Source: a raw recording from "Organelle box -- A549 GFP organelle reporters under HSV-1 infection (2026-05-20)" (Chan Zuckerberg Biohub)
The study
A collection of live A549 human lung adenocarcinoma cells, each well carrying one GFP-tagged organelle marker, uninfected or given mCherry-tagged herpes simplex virus 1 (HSV-1), to record organelles and cell state over time. With this marker there are 15 infected fields (well B3) and 9 uninfected control fields (well A3); fields of one well may overlap and are not independent replicates.

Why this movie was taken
It is one of the infected fields (MOI 3), not chosen for what it shows. Top left: GFP-LAMP1, a lysosome marker, as a maximum projection that may not span the whole cell depth. Top right: label-free phase, one plane. Bottom left: viral mCherry, which fills infected cells, one plane. Bottom right: Hoechst (DNA), one plane. Spinning-disk confocal, 0.349 µm per pixel. There are 8 frames, at 0, 3, 6, 9, 12, 15, 18 and 21 h after virus was added; cells can move, divide or detach unseen between them. Contrast is fixed, fluorescence is shown with gamma 0.7 and bright parts can saturate. Bleaching, drift and focus are not corrected.

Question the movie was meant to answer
Do the LAMP1 signal, cell shape, nuclei and viral mCherry change over 21 h after virus is added, and if so when and in which cells?

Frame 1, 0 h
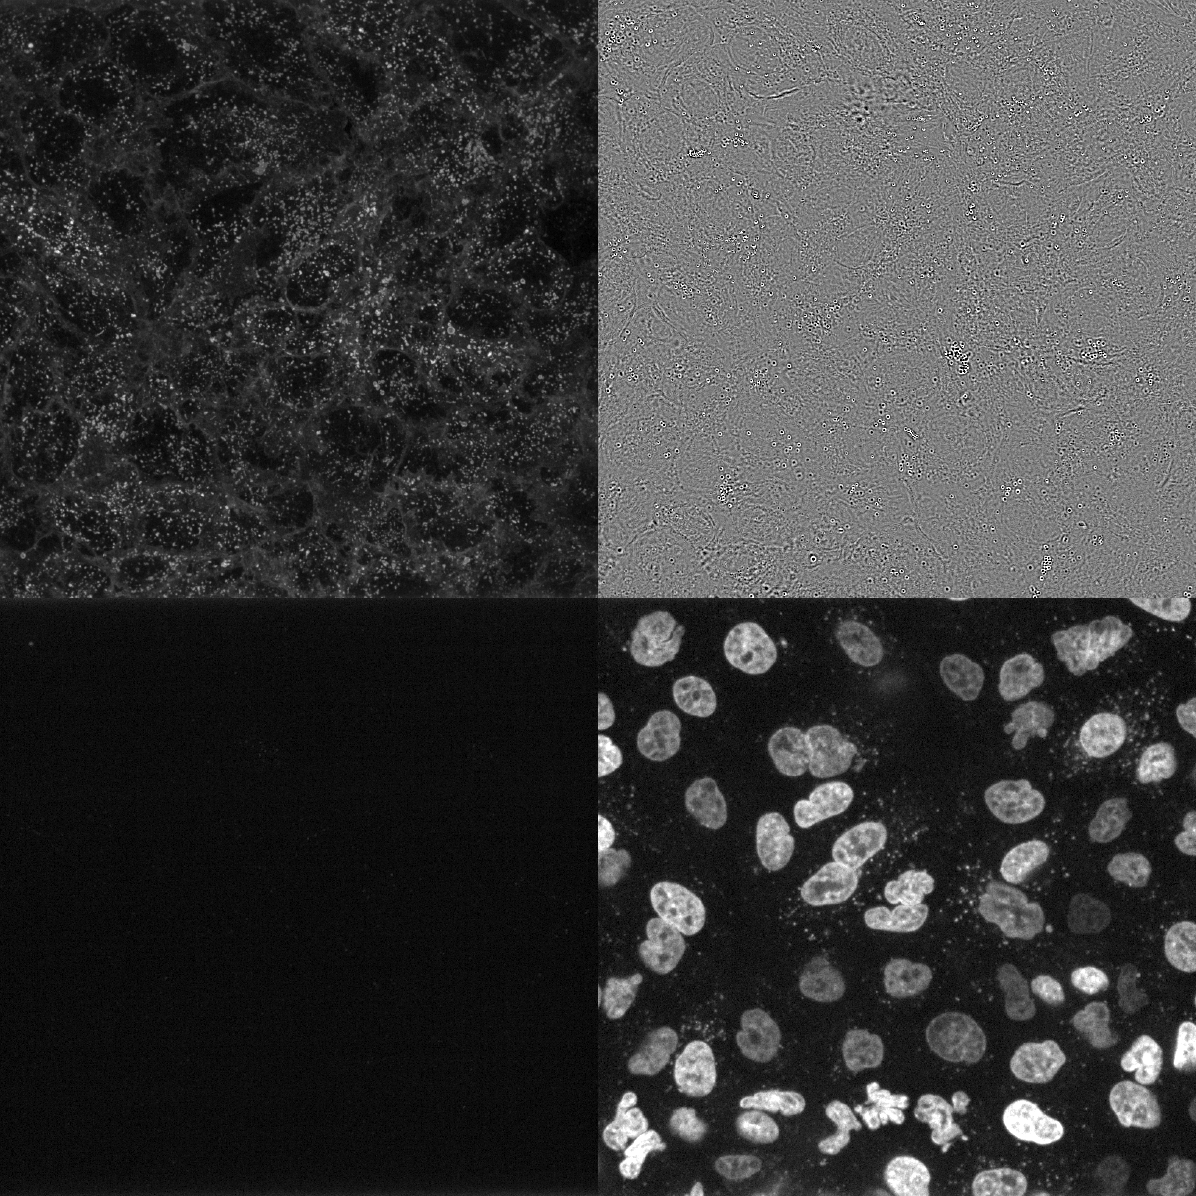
These A549 cells form a flat, nearly confluent epithelial sheet, and their degradative system looks intact. GFP-LAMP1, a glycoprotein of the lysosomal membrane, marks well over two thousand small separate puncta, scattered through the cytoplasm around dark nuclear areas. These are lysosomes and late endosomes, which normally move along microtubules, fuse with incoming endosomes and autophagosomes, and digest their contents. Fainter LAMP1 along cell borders is probably protein passing through the plasma membrane on its way to lysosomes.

HSV-1 is known to enter by membrane fusion, at the surface or from endosomes, and to send its capsid to the nucleus, where viral genes are transcribed and DNA is replicated. At MOI 3, random delivery would put at least one infectious particle in about 95% of cells, though at different times. No cell has whole-cell mCherry yet, as expected before viral genes are expressed. The few faint mCherry specks also occur in uninfected cells at 0 h, so they are probably autofluorescent vesicles rather than incoming virus, and they cannot show which cells carry it.

Most nuclei are oval, with textured chromatin and dark gaps that are probably nucleoli. Several are strongly lobed or fragmented-looking, so irregular nuclei predate any visible infection and cannot later be credited to virus by shape alone. Faint Hoechst specks outside nuclei could be dye trapped in acidic vesicles or mitochondrial DNA.

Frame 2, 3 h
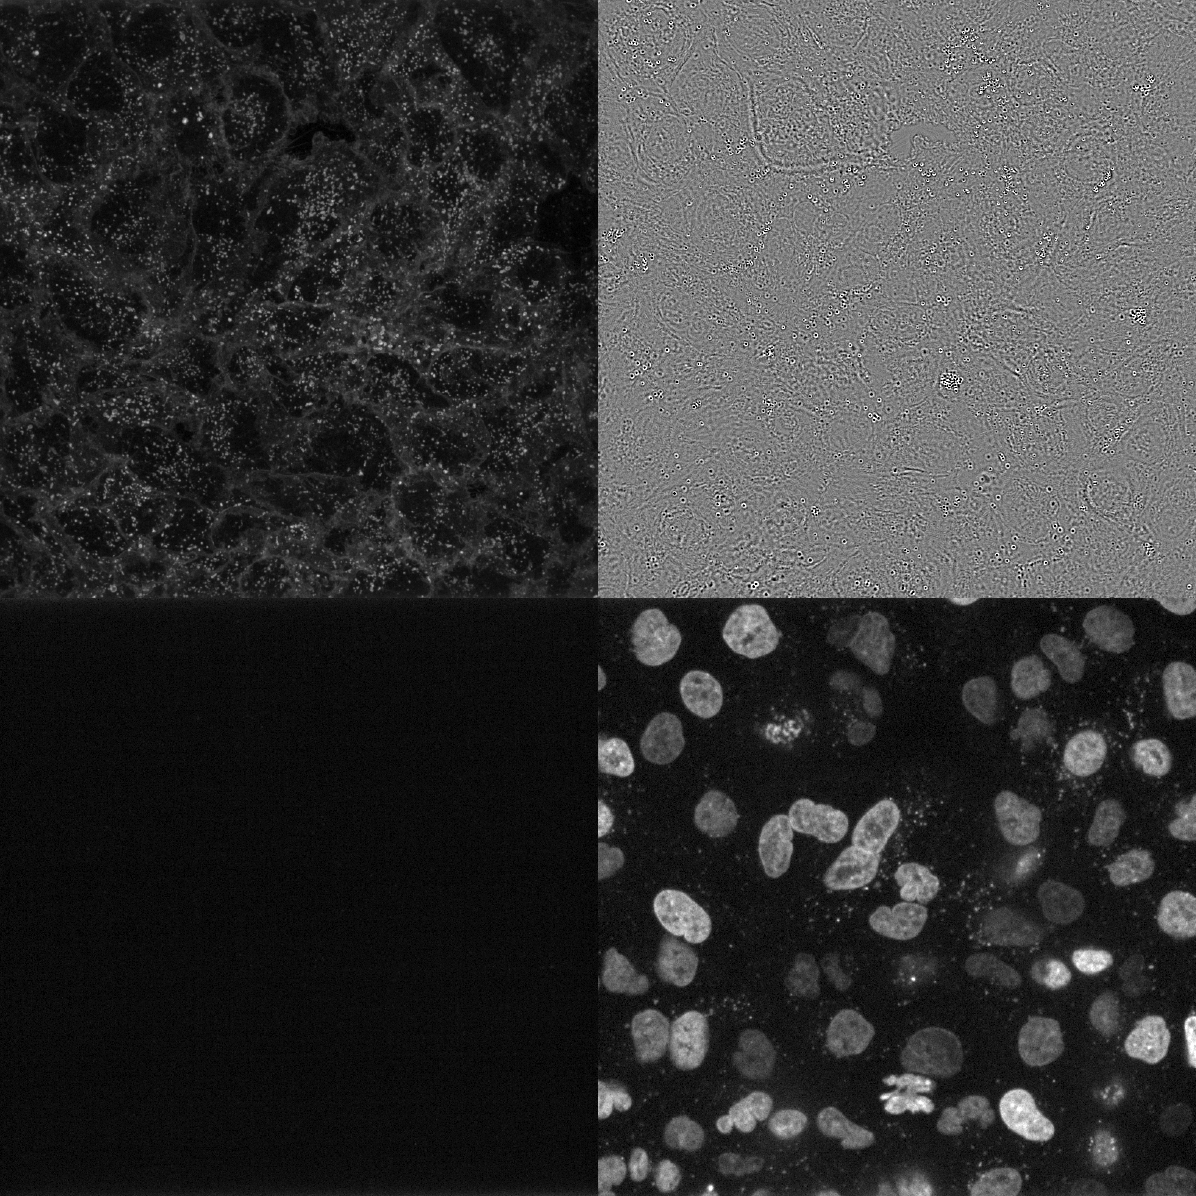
The sheet has not yet entered a visible phase of viral protein production: viral mCherry is still at background in every cell. In other HSV-1 infections, immediate-early genes are already active by about 3 h, so infection could be under way before the reporter becomes detectable. GFP-LAMP1 still marks abundant dispersed puncta, with no obvious swelling or perinuclear collapse, so the lysosomal population looks largely preserved.

Many nuclei are dimmer, with smoother chromatin and less distinct nucleolar gaps. Early viral remodelling of the nucleus is possible, but a focus shift or Hoechst loss could do the same. One nuclear area now holds clumped DNA, which abnormal mitosis or nuclear fragmentation could explain. A lower nucleus shows several condensed bands; a nucleus in nearly the same place was already deeply lobed at 0 h, so this defect probably predates infection.

Near the clumped DNA, a cell has gained a sharp phase border, and beside it a small gap free of LAMP1 and phase texture has opened, suggesting local retraction or detachment. Without mCherry, neither can be credited to virus.

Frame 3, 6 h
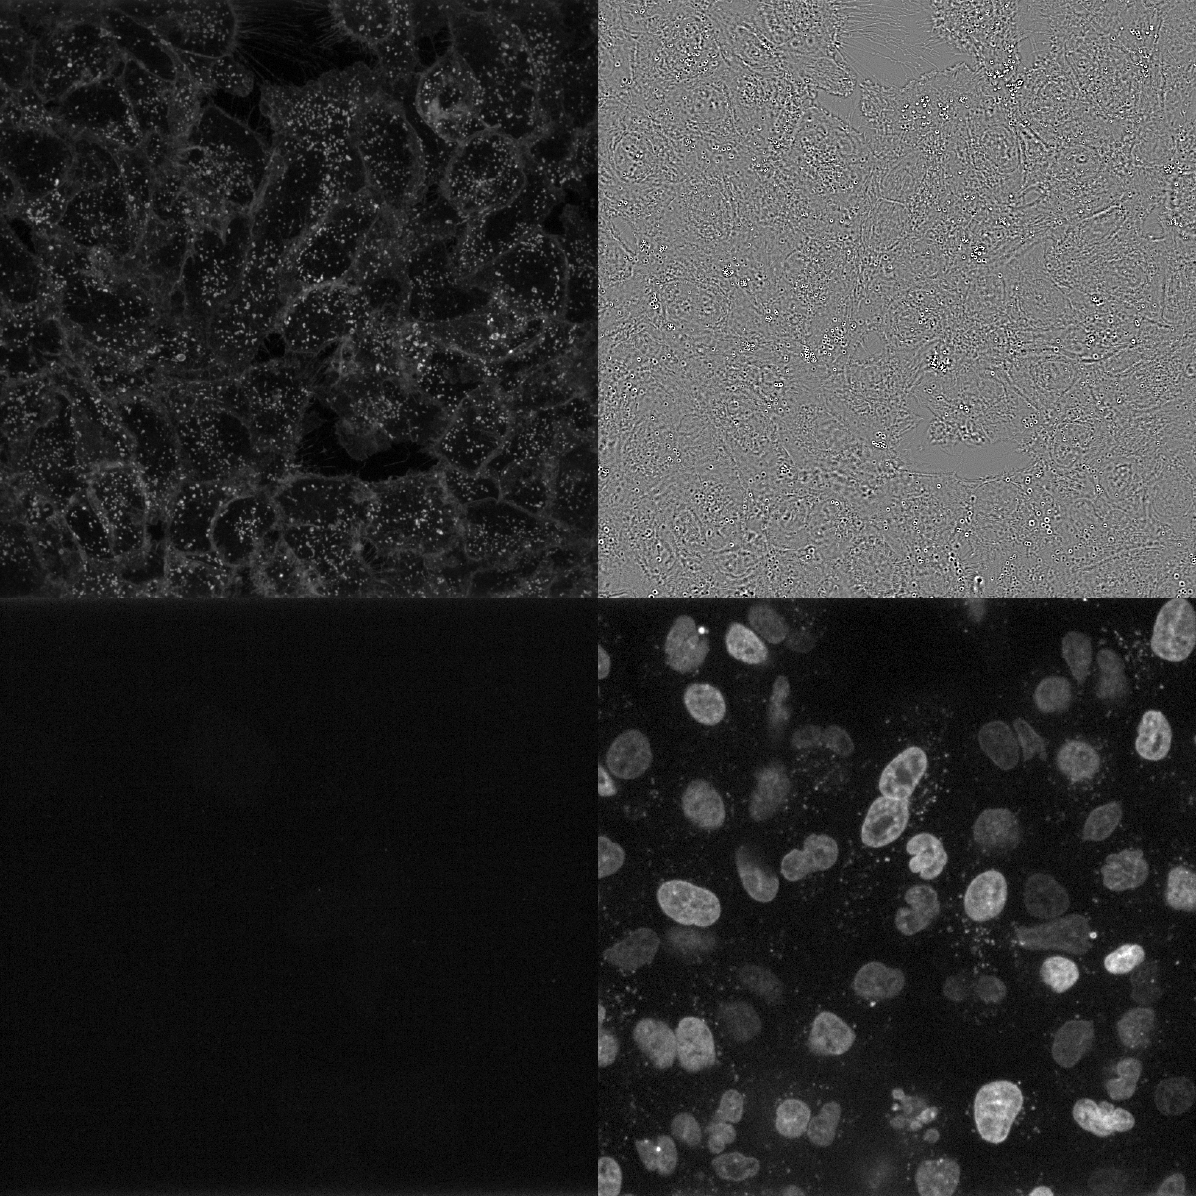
The epithelial sheet starts to open just as the first viral protein becomes faintly detectable. Viral mCherry is barely above background in three places: an upper-left cell, the central area and a broad lower patch. Most cells still show none. Two wide gaps have opened, one at the upper edge and one in the lower middle between the central and lower mCherry patches, baring roughly 2–3% of the field. Fine parallel strands, faint in GFP-LAMP1 and clear in phase at the upper gap, cross the bare substrate. They are probably retraction fibres, membrane tethers left at adhesions as cells pull back.

Three uninfected fields, which began sparser, are closing their gaps over these hours, so opening is not the default behaviour of these cells. Early HSV-1 effects on actin and adhesion are therefore a reasonable candidate, but crowding differs between the wells and cells without reporter also border the gaps.

LAMP1 puncta remain dispersed, with sharper cell outlines in places and no clear enlargement or brightening.

The lower condensed DNA bands have given way to a cluster of small DNA bodies in nearly the same place, probably the end of a nuclear failure already visible as deep lobing at 0 h. Elsewhere many nuclei keep textured chromatin and nucleolar gaps, which argues against sheet-wide nuclear remodelling.

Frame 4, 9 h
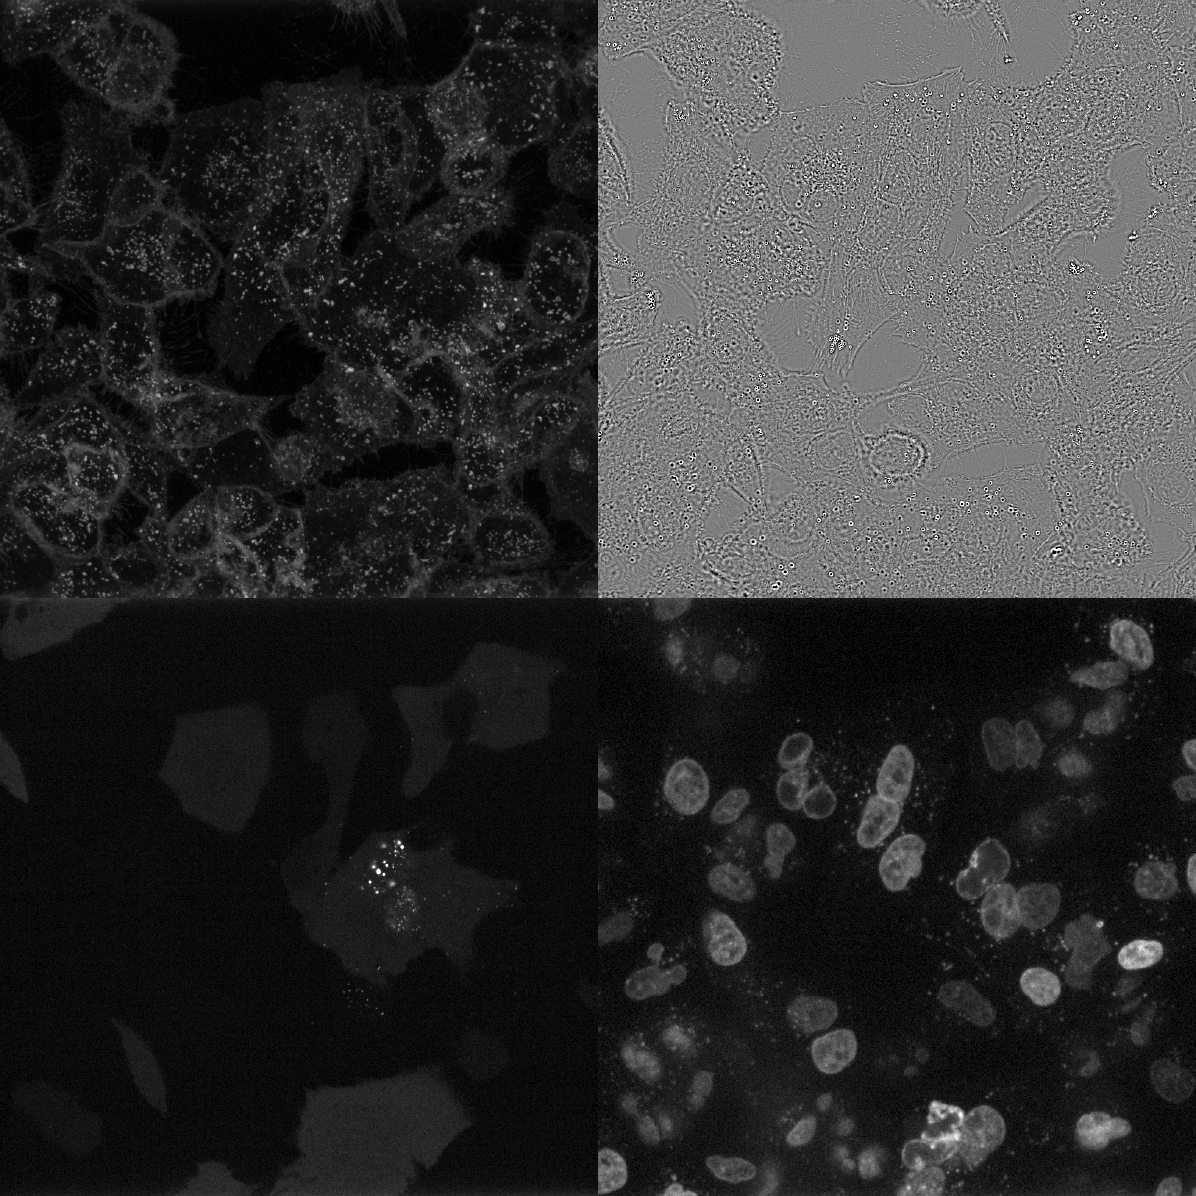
Viral gene expression has become obvious, but unevenly: about a dozen cells carry a dim, whole-cell viral mCherry signal while most neighbours remain at background. The three faint areas of 6 h are among the positives. At MOI 3 most cells probably received virus, so this spread more likely reflects differences in entry time, genome number or antiviral restraint than which cells were exposed. In Vero cells at MOI 5, onset also differed by more than 3 h between cells (PMC5671993).

The nuclei inside several positive cells have been reorganised. Their Hoechst signal is hollow, with DNA pushed to the rim and, in some, into bright clumps, whereas many mCherry-negative cells keep textured chromatin. The upper-left cell that was faint at 6 h now shows three such nuclei. In HSV-1 infection, expanding viral replication compartments displace host chromatin this way (PMC6832731). In the central cell, bright mCherry puncta overlie a hollow nucleus and finer specks its neighbour, possibly viral assemblies or aggregates.

The sheet opens sharply in the same interval: bare substrate rises from about 2–3% to 11–12% of the field. A cell beside one gap has rounded without detectable mCherry, so retraction is not confined to reporter-positive cells. GFP-LAMP1 stays punctate and dispersed in positive and negative cells alike, so lysosomes show no consistent collapse, although puncta are fewer per cell area than at 6 h.

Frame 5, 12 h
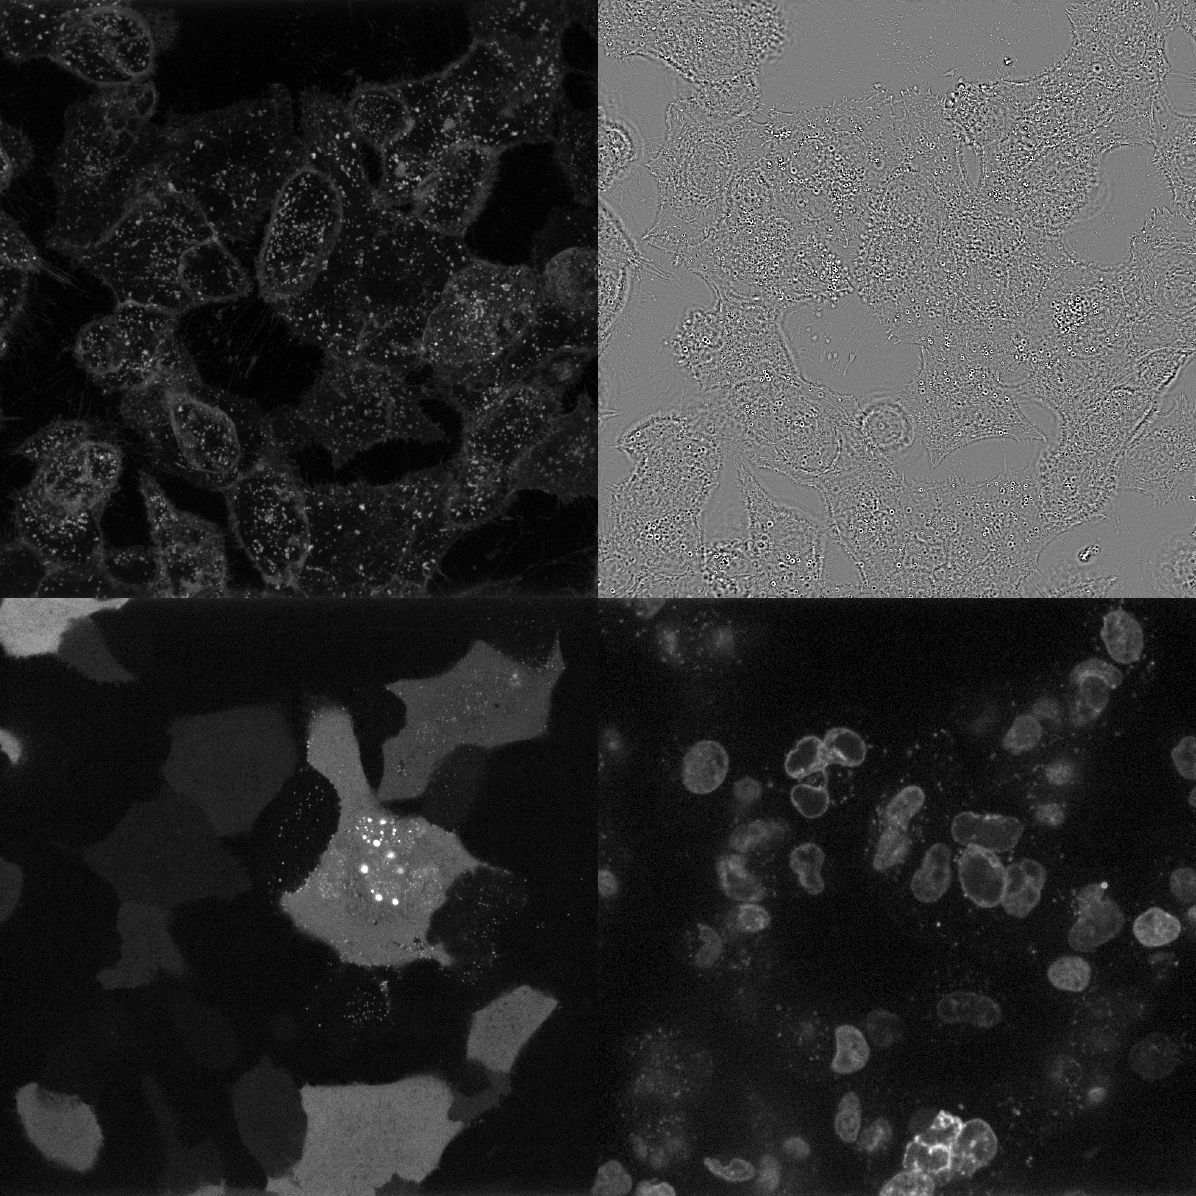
Viral gene expression is accelerating in most of the cells that started first and appearing in others. Viral mCherry has risen five- to six-fold in the central cell and strongly in several other early positives, yet the upper-left cell with three hollow nuclei, as bright as the central cell at 9 h, has gained only about 40%. New dim cells now join them, either late starters or targets of cell-to-cell spread.

The central cell and its elongated neighbour now form one nearly even mCherry territory over at least three nuclei, and the upper-right pair looks joined too. HSV-1 glycoproteins can fuse cells, so early syncytia are plausible, but parallel rises in expression, overlap or pre-existing multinucleation are not excluded. Inside, mCherry foci have enlarged, while fine puncta dot neighbours to the left, right and below that lack whole-cell signal; these could be released particles or vesicles.

Chromatin margination has sharpened, and the three-nucleus cell shows bright-rimmed hollow nuclei while staying dim, so nuclear remodelling does not simply track mCherry level.

Gaps have widened to about a fifth of the field, and some compact cells with strong LAMP1 outlines are mCherry-negative or dim. LAMP1 puncta remain dispersed in the brightest cells, so strong viral expression has not collapsed lysosomes.

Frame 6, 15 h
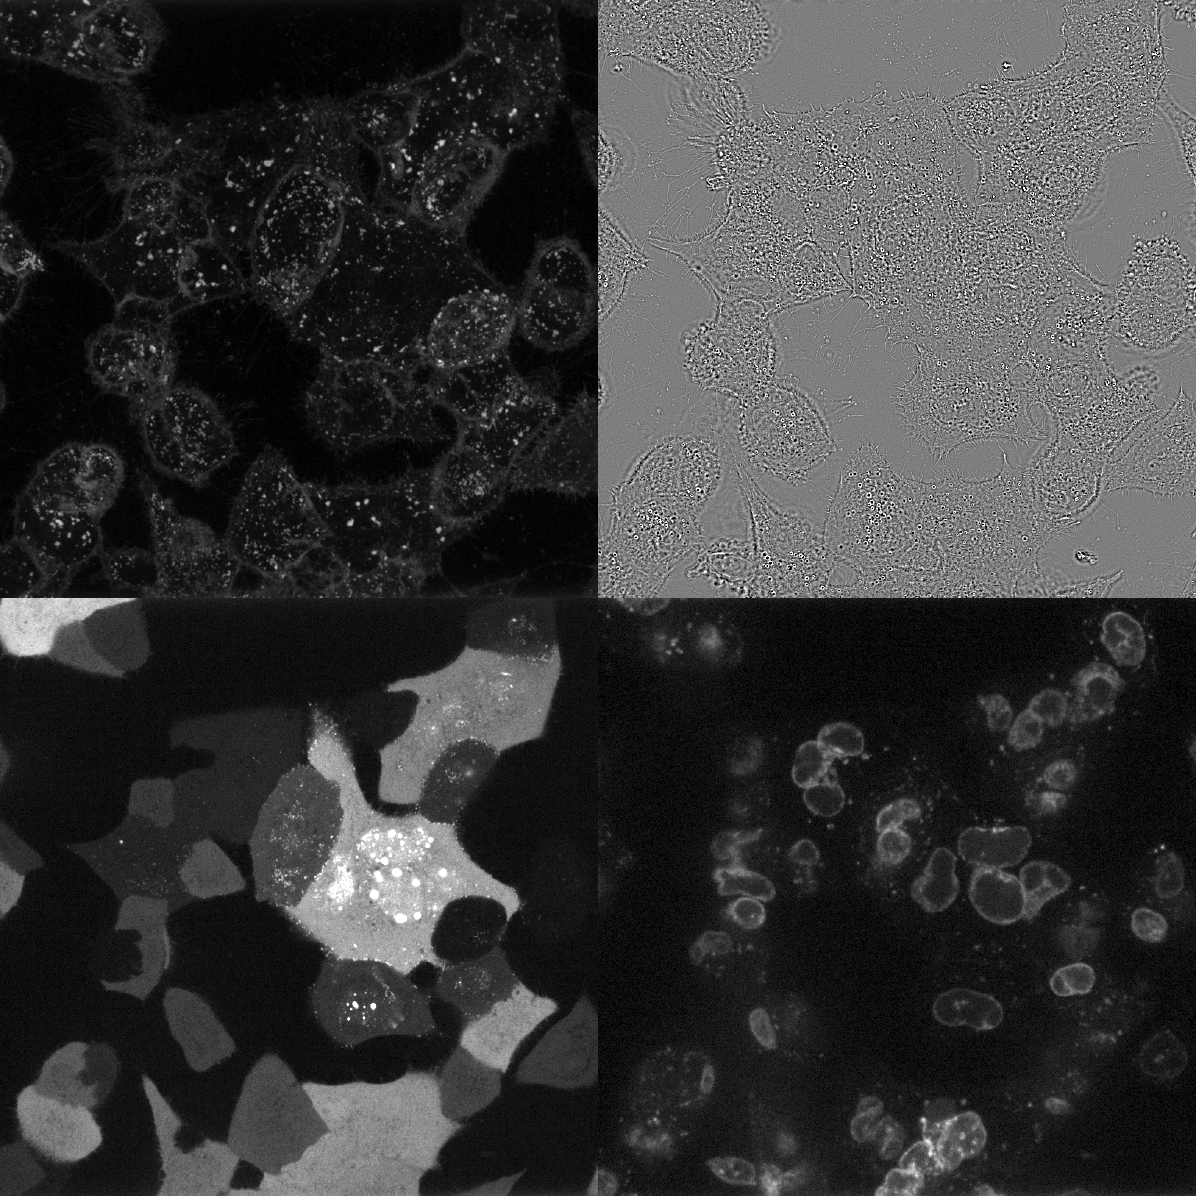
Infection is now reaching most of the remaining cells, while most early positives keep accumulating viral mCherry. The left and lower neighbours of the central bright territory, which carried only puncta at 12 h, now fill with mCherry, so those puncta could have been incoming particles or early viral products. Their sharp borders and lower signal suggest they have not fused with it. The right-hand neighbour, which also carried puncta at 12 h, keeps a few but stays near background.

Large mCherry foci multiply over the central nuclei and appear over the lower neighbour's nucleus, probably nuclear viral assemblies or aggregates of tagged protein. DNA-rimmed hollow nuclei are now widespread. The upper-left cell with three hollow nuclei stays dim, suggesting restrained reporter expression despite advanced chromatin remodelling.

GFP-LAMP1 puncta look coarser and more clumped in many cells, and sparser in the central territory. In uninfected fields puncta become slightly smaller over the same hours, so clustering or enlargement in this infected sheet is plausible, though projection depth and focus could contribute. The sheet retracts further, leaving fibres, with about a quarter of the field bare. One compact right-edge cell carries only faint mCherry and had none detectable when compact at 12 h, so rounding can come before clear reporter.

